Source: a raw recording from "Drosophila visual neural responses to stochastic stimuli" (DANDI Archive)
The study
The authors image neurons of the motion-detection circuit in the optic lobe of living fruit flies during visual stimulation, and manipulate ion channel expression in single cell types to ask how input timing relates to the speed tuning of motion detection. Mi1 is an excitatory medulla input to the direction-selective, light-edge T4 cells.

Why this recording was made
It is one of many in the collection. This female is a control with no manipulation listed (Mi1_GC6f); other flies carry para sodium channel RNAi in Mi1. One two-photon panel (930 nm excitation) shows GCaMP6f in Mi1 neurons, brighter when calcium rises. The clip runs 0 to 59.69 s, 195 frames, each averaging 4 raw frames (about 0.31 s), so faster changes are blurred. Times assume 13 Hz; the series header says 3 Hz, taken to be an error. The session used visual stimuli, but what was shown and when is not stored. Stripes or uniform flicker are probably stray stimulus light. Stored frames appear already motion-corrected, which can leave black margins and jumps. Smoothed by 1 px, fixed contrast, no bleaching correction; scale not recorded, orientation uncertain.

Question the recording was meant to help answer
How does calcium in unmanipulated Mi1 neurons vary over time during visual stimulation?

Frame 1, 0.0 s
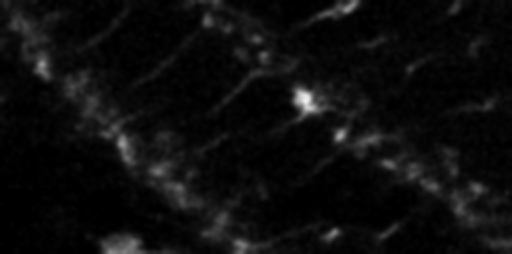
Mi1 neurons repeat once per visual column across the medulla and carry brightness increases toward motion detection. From other work, light hyperpolarizes L1, whose reduced glutamate release is thought to relieve inhibition of Mi1, although GABA receptors also shape ON responses and losing the glutamate receptor from single cell types leaves them largely intact [PMC6845231]. Mi1 then depolarizes, calcium enters, and its cholinergic terminals in layer M10 probably excite T4 dendrites [PMC5435463]. T4 compares this input with differently timed neighbours, so Mi1 kinetics should influence speed tuning. The wider study asks whether the Para sodium channel shapes that timing; this control fly shows calcium with the channel intact.

In this section the Mi1 neurites run roughly parallel as thin processes between two bands of beaded arbors, as expected for columnar cells that branch in M1, M5 and M9/10. Neurites also continue past the band with the brightest varicosity, so that band is probably M5. The other could be M9/10 or M1; the rounded profile beyond it might be a cell body, but the frame does not settle this.

At this moment GCaMP6f is patchy: one varicosity is intense, several boutons are moderate and the linking neurites are dim. A single frame cannot separate active calcium from differences in expression, membrane packing or focal depth, so this is a starting level, not evidence of a response.

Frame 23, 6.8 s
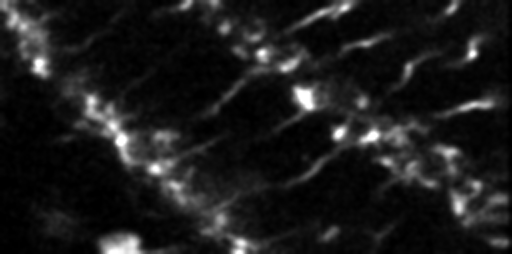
Mi1 calcium comes in sub-second pulses, and the columns do not all follow one time course. GCaMP6f rises and falls in both bands at about 0.6, 1.2, 2.2 and 4.0 s. The intense varicosity dims by 3.4 s while the adjoining M5 boutons toward the presumed cell body gain signal. A much larger rise then arrives abruptly: within one frame, at 6.8 s, many boutons in both bands brighten up to about twofold. One column departs from this. Its cluster in the band away from the bright varicosity, and the M5 bouton its neurite points toward, peak together at 1.2 s and are dim by 6.8 s, while adjoining boutons reach their highest level so far. This divergence is hard to explain by a uniform change in light or gain, and fits columns receiving different luminance histories, each Mi1 following its own patch of the visual field.

The late rise probably reflects depolarization-driven calcium entry, perhaps after a broad brightening. However, the presumed cell body also brightens, slowly from about 4 s and then with the peak, and some neurites look longer and sharper, so a small focal shift may contribute. Without stimulus timing, neither ON responses nor their latency can be assigned.

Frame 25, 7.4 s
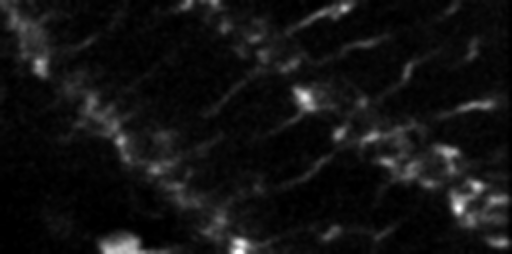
Calcium now falls quickly in most of the Mi1 columns that were bright at 6.8 s. GCaMP6f drops in boutons of both bands by 7.1 s and further by 7.4 s, leaving the band on the presumed cell body's side at a fraction of its peak. Boutons dim in place while several neurites keep their outlines, so calcium clearance explains this better than focal drift, and much of the preceding rise was probably calcium too.

The fall is not shared by all columns. At one end of the array, the arbors hold their signal or brighten slightly, and a neurite there stands out more along its length, with a bouton still bright in the opposite band. This again fits separate visual inputs.

Probably the dimming columns lost their ON drive, through local darkening or decay of a transient response. Renewed L1 glutamate release would then inhibit Mi1, calcium channels would close, and pumps would clear the calcium. GCaMP6f unbinding and frame averaging make the true fall look slower.

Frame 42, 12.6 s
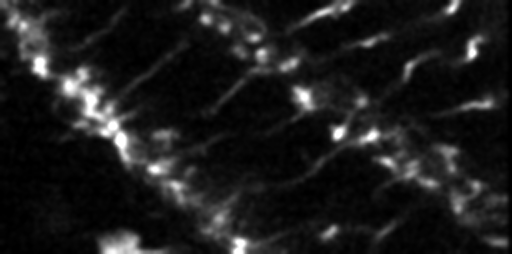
Mi1 calcium rises and falls repeatedly, with neighbouring columns partly out of step. GCaMP6f climbs in the central columns by 9.8 s, both in the band on the presumed cell body's side and in the boutons their neurites point toward in the opposite band. An adjoining bouton is brighter at 8.3 and 10.8 s than at 9.8 s, and the intense varicosity also strengthens at 10.8 s. After a widespread trough at 11.7 s, many arbors brighten strongly by 12.6 s, several beyond their earlier level.

Matching changes in the two bands suggest depolarization spreading through whole columnar cells. The presumed cell body changes much less, arguing against a simple gain change, though focus may add to the sharper neurites.

The columns that held signal at 7.4 s dim by 9.2 s and stay relatively weak, so their activity was delayed rather than sustained. Probably a changing luminance pattern repeatedly relieves and restores L1 inhibition, with the last rise reflecting a broader brightening.

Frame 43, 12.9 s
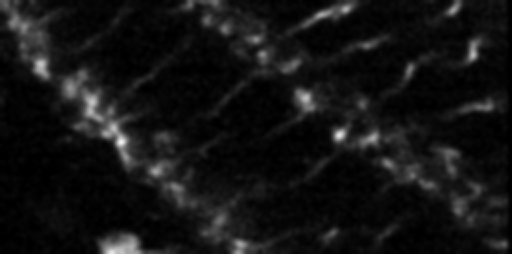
Mi1 calcium falls across nearly the whole array within about 0.3 s of its strong peak, so the rise at 12.6 s was brief rather than the start of a plateau. GCaMP6f drops by roughly 40% in boutons of both bands at once; the band on the presumed cell body's side loses the most absolute signal because it was brightest, and its chains of varicosities dim but keep their layout. Unlike the fall at 7.4 s, no group of columns clearly holds out or brightens, which fits a shared loss of ON drive, such as broad darkening or decay of a common transient.

Calcium entry has probably slowed while pumps and buffers clear the small boutons, whose high surface-to-volume ratio favours fast recovery. The speed is near what GCaMP6f can report, and several boutons saturate the display at the peak, so their true fall is larger. The presumed cell body loses only about a tenth, arguing against a global gain change as the whole explanation. The tissue also shifted slightly, so a focal change may exaggerate the fall.

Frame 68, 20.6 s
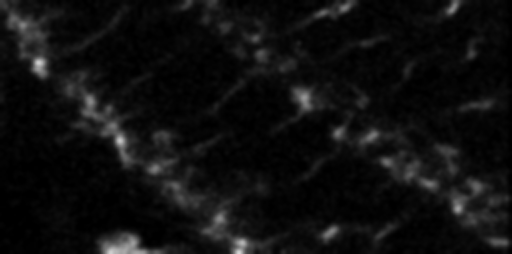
Mi1 calcium goes through further whole-array swings, but the columns leading each peak change. GCaMP6f peaks first at 13.8 s, mainly in the central bouton and the next varicosities along in the band on the presumed cell body's side. At 15.4 s the chain on the other side of that bouton leads instead, together with the M5 bouton its neurite points toward. After low levels at 16–17.5 s come two separate peaks, 18.2 and 19.4 s, with a trough at 18.5 s; in the second, the central bouton and next varicosities lead again. Most columns are dim by 20.6 s. Columns nearer the presumed cell body join mainly at 19.4 s, and their neurites keep signal at 20.6 s while others fade.

Each Mi1 therefore probably combines a shared luminance drive with its own local input, as expected if a varied stimulus modulates L1 inhibition column by column. The repeated recovery argues against bleaching. The presumed cell body does not rise at 18.2 or 19.4 s, which argues against gain changes there. The peaks follow one another irregularly, about 1–3 s apart, with no evident rhythm, and slight focal movement may still alter the thin neurites.

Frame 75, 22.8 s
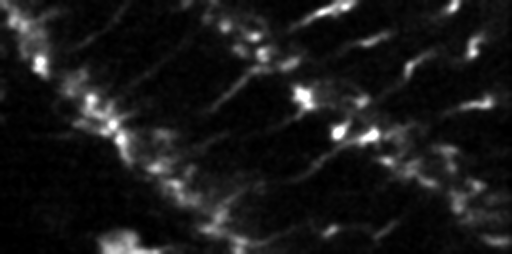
Most Mi1 columns show a calcium transient almost together at 22.8 s, after smaller, more local events. At 20.9 s GCaMP6f climbs mainly in the intense M5 varicosity, while much of the opposite band stays level. Other boutons brighten modestly by 21.2 s. Most have faded by 22.2–22.5 s, but the M5 boutons toward the presumed-cell-body end peak at 22.2 s, as the central ones reach a trough. Within one frame at 22.8 s, boutons in the central columns then brighten two- to threefold in both bands, along with linking neurites and segments continuing past M5.

That spread along the neurites suggests whole columnar cells depolarize and admit calcium, probably because brightening over their part of the visual field relieved L1 inhibition. The columns nearest the presumed cell body join only partly: their boutons rise by roughly half or more from the preceding frame, many ending near their levels of a few frames earlier. The presumed cell body gains about a third. A uniform gain change or stray light cannot produce such unequal rises, though it could add to the shared part, and structures brightening in place make focal drift an unlikely main cause. Frame averaging hides how fast the onset really was.

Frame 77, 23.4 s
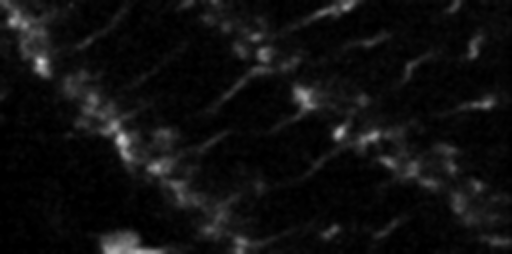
The Mi1 transient ends in two steps, with neighbouring columns leaving their peak at different times. By 23.1 s, several central boutons in the band on the presumed cell body's side have already dimmed, while the next varicosities along hold or gain GCaMP6f signal. By 23.4 s calcium has dropped in nearly all boutons of both bands, including the intense M5 varicosity and the segments continuing past it. Even the columns nearest the presumed cell body, which joined the rise only partly, are dimmer.

The first step fits local differences in visual input. The second, shared step probably reflects a broad loss of ON drive, with L1 inhibition returning, calcium entry slowing and the small boutons clearing quickly.

Some neurites between the bands keep their signal at 23.4 s while others fall, and the presumed cell body, unchanged at 23.1 s, loses about a quarter, roughly half the fractional loss in the boutons. That leaves room for a small gain or focus contribution to the shared step, but not for either as the whole cause.

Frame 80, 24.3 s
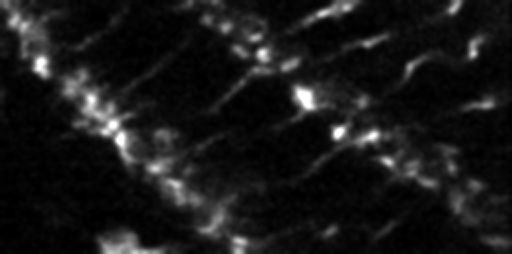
Mi1 calcium pulses twice in under a second, so drive to these cells can return almost as soon as it fades. GCaMP6f rises in boutons of both bands at 23.7 s, falls back part of the way at 24.0 s, then rises again at 24.3 s. At 24.0 s the boutons have lost about a quarter of their signal and stay above the trough at 23.4 s, so the second pulse builds on residual calcium. The segments continuing past M5 follow both pulses, consistent with whole-cell depolarization.

The pulses weight the columns differently. In the band on the presumed cell body's side, the central bouton and next varicosities are stronger in the first, whereas the intense M5 varicosity and several M5 boutons beside it are stronger in the second. Probably a rapidly changing luminance pattern twice relieved L1 inhibition, with local input setting each column's share.

The presumed cell body moves the same way by only about a tenth, arguing against gain changes as the main cause, though rapid focal movement could contribute. Because calcium reverses between consecutive averaged frames, single 0.3 s frames only just resolve these changes.

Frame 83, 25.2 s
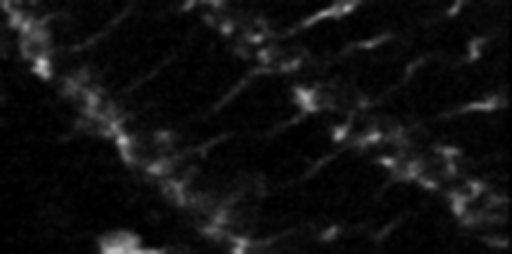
Mi1 calcium holds its second pulse for one more averaged frame, then collapses in most columns. At 24.6 s GCaMP6f has already slipped in some boutons of both bands, while the next varicosities along hold or gain signal. By 24.9 s it drops by about 40% in central boutons of both bands, including the intense M5 varicosity, and by 25.2 s the signal levels off, some boutons dimming a little more and others unchanged. That fast-then-flat fall fits a shared loss of ON drive, with calcium entry stopping first and then little residual calcium left to clear.

The columns nearest the presumed cell body differ again: three of their M5 varicosities keep nearly the same signal from 24.6 to 25.2 s, although the boutons farthest along the array fall with the rest. These columns were barely raised by the pulse, so they have little to lose, which fits a drive centred on neighbouring columns. The presumed cell body stays nearly steady at 25.2 s after a small drop and many linking neurites persist, arguing against a global gain drop.

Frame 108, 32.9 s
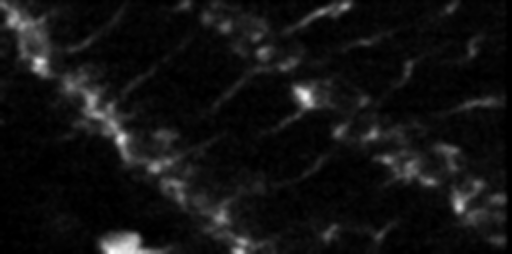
Mi1 columns keep taking turns, through a rapid series of calcium peaks. A broad rise at 25.8 s fades, and by 26.5 s the central bouton and the next varicosities along hold more GCaMP6f than the adjoining chain and most M5 boutons. A second broad peak follows at 27.1–27.4 s. One column then stays active alone: at 29.2–29.8 s a cluster in the chain, the neurite leaving it and the M5 bouton that neurite reaches are all at least twice their usual level while most neighbours are near baseline. The intense M5 varicosity is bright at 30.5 s. After a trough at 31.1 s, the central chain, the central bouton and many other boutons surge at 31.7 s and fall by 32.9 s.

Because cluster, neurite and M5 bouton rise and fall together with no detectable delay, calcium in this Mi1 probably reports a signal shared by the whole cell. The two bands can still look unequal at one moment, with several M5 boutons stronger at 27.4 s and the chain at 31.7 s, but these are mostly different columns, so no branch-specific process is needed. One M5 bouton nearer the presumed cell body brightens as most others fade at 32.9 s, consistent with staggered local luminance drive. The presumed cell body brightens slowly over these seconds, which suggests slight focal drift.

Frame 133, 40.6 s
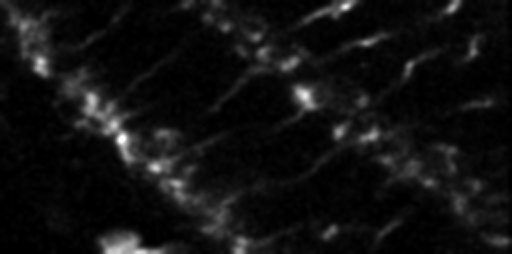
Mi1 activity shifts from columns at the presumed-cell-body end of the array to the central columns, with two shared pulses on the way. The M5 bouton that brightened at 32.9 s stays strong to 34.2 s, then fades into a trough across the whole array at 36.0 s. At 36.3 s the M5 boutons at the presumed-cell-body end brighten two- to threefold, ahead of the rest, and at 36.6 s GCaMP6f rises in nearly all boutons of both bands. By 36.9 s the central chain in the opposite band has fallen back while this M5 group remains bright. A second shared pulse at 37.8 s is again strongest there. The M5 group then fades, and by 40.6 s it is dim while the central chain and several central M5 boutons are brighter.

Leading by a frame and outlasting the others suggests that these columns received local drive on top of a common one. Opposite changes at the two sites by 40.6 s argue against a gain change or bleaching. The segment past M5 beside the fading group also dims, supporting column-wide calcium changes, though slight focal movement could contribute.

Probably local brightening reached these columns at different times, relieving L1 inhibition in turn. A luminance feature crossing neighbouring retinotopic columns or unrelated local fluctuations could both look like this.

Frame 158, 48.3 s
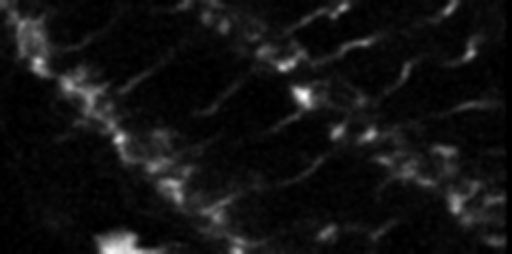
Mi1 columns pass from a trough at 41.8 s through three strong pulses to a deeper trough at 47.1–47.4 s, then recover with different columns leading. At 42.2 s the central bouton and the next varicosities along rise alone in the band on the presumed cell body's side; by 42.8 s other columns in both bands have joined, and at 43.1 s all are fading. At 44.3 s the adjoining chain, the intense M5 varicosity and much of the M5 band are bright together, and after a dip at 44.6 s most columns pulse again at 45.2 s, fitting repeated broad ON drive added to local input.

The decline is uneven: at 45.8–46.2 s the chain has dimmed, yet many M5 boutons and segments past M5 keep their signal. By 47.1 s GCaMP6f is low in both bands. The lingering M5 boutons probably belong to columns whose arbors in the opposite band lie elsewhere in the section or beyond its edge, so their persistence does not require separate calcium handling in M5 branches.

At 48.0 s the chain cluster and its M5 bouton brighten together again, and by 48.3 s both are falling while signal remains clearest on either side of the central bouton. The presumed cell body also fluctuates, rising at 44.3 and 45.2 s and falling at 47.4 s, but by less than the boutons, so gain or focus may contribute without explaining the column differences.

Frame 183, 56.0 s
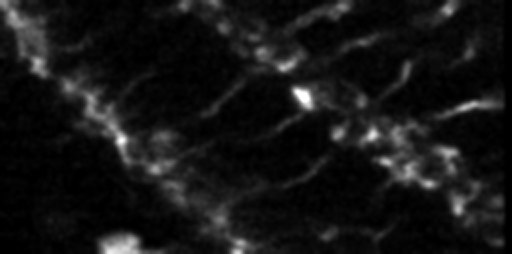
Mi1 columns go from a local response to a shared peak, after which the columns at the presumed-cell-body end lead. After a trough at 49.2–49.5 s, GCaMP6f rises at 50.8–51.1 s mainly in the chain beside the central bouton, then falls by 52.3 s. At 53.2 s both bands brighten sharply, led by the central bouton, the next varicosities along and the arbor at the far end, and the signal is already declining at 53.5 s. By 54.2 s most columns are dim.

At 54.8 s the M5 boutons toward the presumed-cell-body end, a segment past them and the intense M5 varicosity brighten, while the central chain stays low. The group weakens somewhat at 55.4 s and recovers by 56.0 s, when the central chain begins to rise as well. In the opposite band, the arbors at the same end of the array also brighten at 54.8 s and dim at 55.4 s. The activity therefore probably belongs to whole columns there, rather than to M5 branches alone. The intense varicosity's own partner in the opposite band is not clear from the shared time courses.

The swelling between the bands nearest the presumed cell body, bright until about 52 s, dims as this M5 group rises. These opposite changes fit separate local inputs, not a gain change, although focus may contribute.

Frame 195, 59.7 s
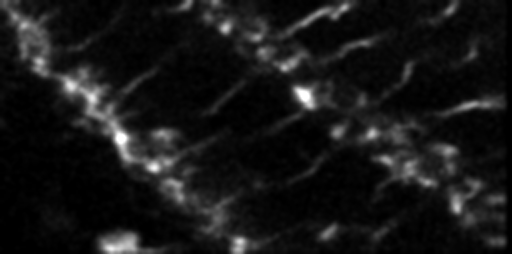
Mi1 activity hands over from the columns at the presumed-cell-body end toward the central columns, ending in one last shared surge. After a broad rise at 56.3–56.6 s that includes the central bouton, GCaMP6f falls along that bouton's chain at 57.2 s, just as the M5 group toward the presumed cell body and several segments past M5 strengthen. The group declines by 58.5 s while the central bouton recovers. At 59.4 s most columns in both bands brighten within one frame, most strongly the chain cluster, its neurite and the M5 bouton it reaches; by 59.7 s they are already falling, though still bright.

The segments and the opposite-band arbors at the same end follow the M5 group, so its signal probably belongs to whole columns. The presumed cell body is at its brightest with this group at 57.2 s, so it may be a cell in those columns, or may share a focal shift with them. Staggered local relief of L1 inhibition is the likely cause, and opposite changes rule out gain alone.

Array brightness shows little net decline over the minute, so bleaching is probably minor. Without stimulus timing, this control fly shows varied, sub-second Mi1 calcium changes but not their latency or speed tuning.

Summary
Mi1 neurons, one per visual column, carry brightness increases toward T4. From other work, light hyperpolarizes L1, which is thought to relieve glutamatergic inhibition of Mi1, with GABAergic inhibition also shaping the response [PMC6845231]; Mi1 then depolarizes and calcium enters. Here GCaMP6f rose and fell repeatedly in boutons of two bands, one probably M5, and in the neurites linking them. More than twenty broad peaks came at irregular intervals of about 1–5 s, the strongest at 6.8, 12.6, 22.8, 24.6, 31.7, 36.6 and 59.4 s, and several collapsed within 0.3–0.6 s (7.4, 12.9 and 23.4 s). Pulses could follow within a second, as at 22.8, 23.7 and 24.3–24.6 s. Roughly half of the variation was common to the array; the rest was local. One column's M5 bouton, neurite and opposite-band cluster rose and fell together throughout, with no detectable delay, as expected for a signal shared by the whole cell. Activity also passed from columns at the presumed-cell-body end to the central columns between 36.3 and 40.6 s, and again between 57.2 and 59.4 s. Mi1 therefore probably combines a shared luminance drive with column-specific input, although wide-field inhibition or state could also shape it. The presumed cell body moved with the shared swings at about a third of their size and brightened slowly over the minute, so some gain or focal change is likely, but neither explains columns changing in opposite directions. Array brightness barely declined, suggesting little bleaching.

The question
The movie answers this partly. It shows that unmanipulated Mi1 calcium varies as brief, irregular transients, partly shared and partly staggered between columns; the array-wide signal has lost its correlation with itself by 0.6 s. The shared component is clearest at 12.6–12.9 s and 22.8–23.4 s, the fast reversals at 23.7–24.3 s, and the staggering at 7.4, 29.2–29.8, 36.3–36.9 and 57.2 s. It does not show that any transient was evoked by the stimulus, because stimulus timing is missing, so latency, ON preference and speed tuning cannot be assigned. Averaging and GCaMP6f kinetics blur changes faster than about 0.3 s, and one control fly without a para-RNAi comparison says nothing about the sodium channel's role.

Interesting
1. In the column that can be followed across both bands, M5 bouton, neurite and opposite-band cluster share one time course (correlation about 0.8). Moments when one band looked stronger mostly reflect different columns being active. Confidence is fairly high for this column and low for the others, whose partners are less certain or near the edge of the section. Sparse labelling with volumetric imaging of single Mi1 neurons would test whether branches ever diverge.

2. The presumed cell body changes less than the boutons, but not randomly: beyond the shared swings it follows the arbors at its own end of the array. It could be a cell of those columns with damped calcium because of its large volume, or it could share a focal shift with them. Confidence is low, because its identity is unconfirmed. Paired voltage and calcium imaging of soma and arbors would help.

3. Columns at the presumed-cell-body end brightened one frame before the shared pulse at 36.6 s and outlasted it, and activity later moved to central columns. A feature may have crossed their receptive fields, or local inputs may have fluctuated independently. The staggering is fairly certain, its cause is not. Mapping each column's receptive field and aligning traces to the stimulus, with uniform flicker as a control, would separate these.

